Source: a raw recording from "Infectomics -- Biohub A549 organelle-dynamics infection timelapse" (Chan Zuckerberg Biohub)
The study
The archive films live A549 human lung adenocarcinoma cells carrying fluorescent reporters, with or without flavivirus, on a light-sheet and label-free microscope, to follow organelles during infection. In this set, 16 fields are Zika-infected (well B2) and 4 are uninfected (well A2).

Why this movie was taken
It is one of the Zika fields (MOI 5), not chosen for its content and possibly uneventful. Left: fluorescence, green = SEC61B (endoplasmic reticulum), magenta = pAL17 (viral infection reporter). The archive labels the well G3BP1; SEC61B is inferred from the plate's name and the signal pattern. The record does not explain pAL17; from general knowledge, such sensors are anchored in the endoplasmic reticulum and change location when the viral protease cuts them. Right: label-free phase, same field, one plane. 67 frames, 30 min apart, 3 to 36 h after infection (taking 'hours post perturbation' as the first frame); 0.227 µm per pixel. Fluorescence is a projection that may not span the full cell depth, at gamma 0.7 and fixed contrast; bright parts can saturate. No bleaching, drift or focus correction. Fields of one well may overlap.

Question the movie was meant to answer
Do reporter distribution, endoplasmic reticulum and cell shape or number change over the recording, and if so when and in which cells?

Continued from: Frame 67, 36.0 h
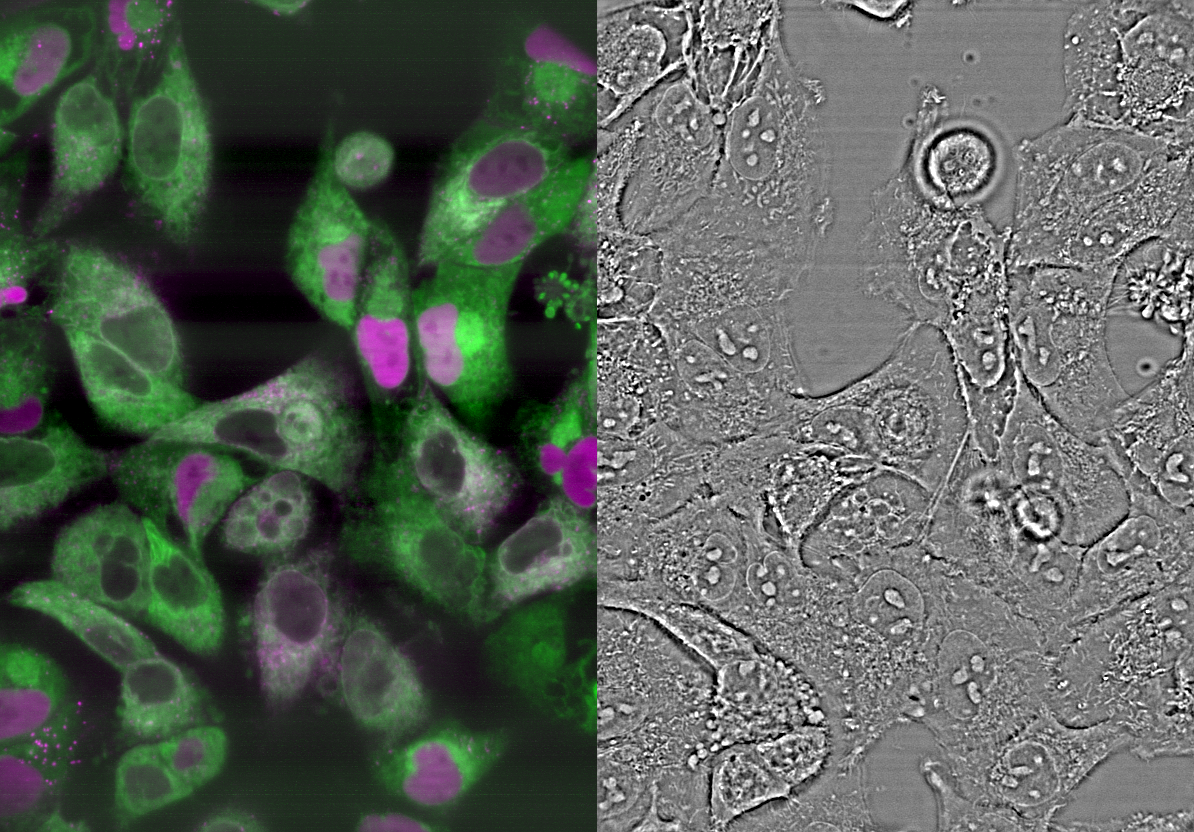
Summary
Zika is known to enter by endocytosis, cut its polyprotein at the ER and fold ER membrane into replication sites. If pAL17 is an ER-anchored protease sensor, as its early ER-like pattern suggests, cleavage would free its fluorescent part to enter nuclei; a published sensor of this type is cut by Zika protease (PMC9640912). Until about 14 h the visible activity was mostly division, and pAL17 stayed on the ER and in cytoplasmic puncta. Nuclear pAL17 then rose cell by cell: from about 14.5 h in the lower cell of the upper-right pair, 16.5 h in the elongated nucleus, 20 h in the tapered cell, and more until about 27 h. Compact SEC61B masses appeared from about 16–17 h near the right edge and from 23 h in several central and lower-left cells, and nuclei beside them bent or cupped. Some pAL17-poor cells still divided quickly at 25–27 h, while others stayed rounded for hours. Of three long-rounded cells, one fragmented at 31 h, one split into two bodies at 32 h and one stayed round to the end. One infected-looking cell broke up at about 33.5 h; most survived.

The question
The movie answers it largely. Reporter and ER both change. By an automated count of nuclei brighter in pAL17 than their surroundings, this field goes from none until about 16 h to about 9 at 21 h and 15 at 26–36 h. Another Zika field reaches about 12, whereas two uninfected fields never exceed 3, and the uninfected field viewed over time shows no nuclear shift like this. Attribution to Zika is therefore well supported, although viral staining and the sensor's design are missing. Many neighbours remain pAL17-poor, and the changes are not all one-way: the elongated nucleus loses about half its signal after 31 h, and some ER masses loosen. Shape changes mostly reflect mitosis, migration and crowding. Divisions add cells, but edge traffic and overlap prevent a reliable net count.

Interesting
1. The order of sensor signal and ER mass differs between cells. In the tapered cell nuclear pAL17 rose about 3 h before the patch; a lower-left cell built a patch from about 23 h with almost no nuclear gain. Zika-induced ER clusters are known to start at many sites from about 16 h and converge beside the nucleus (PMC10754076), so a patch may mark that convergence rather than the start of replication. Confidence is low: few cells, variable sensor level, thickness a confounder. Test: track many cells with a cleavage-dead sensor, then stain for NS3 and double-stranded RNA.

2. Mitotic duration varied widely: about two hours in some cells, 5.5 h in a cell with an ER patch that nevertheless divided, 13 and 19 h in two others, and at least 21 h in the upper one. Zika can cause multipolar spindles in other lines (PMC5303270), but an uninfected field also holds a cell that stays rounded for at least 15 h, so infection is not needed; aneuploidy or light stress may suffice. The variation is certain, its cause is not. Test: add histone and tubulin reporters, compare many mock-infected cells at matched light dose, and inhibit Mps1.

3. The central cell, rounded for about 13 h, split into two bodies, at least one respreading with many SEC61B-bounded compartments and little pAL17. Micronuclei after slippage or missegregation are probable, but vacuoles remain possible. Test: stain DNA, lamin and cGAS, which would also show whether micronuclei trigger innate signalling that affects infection.

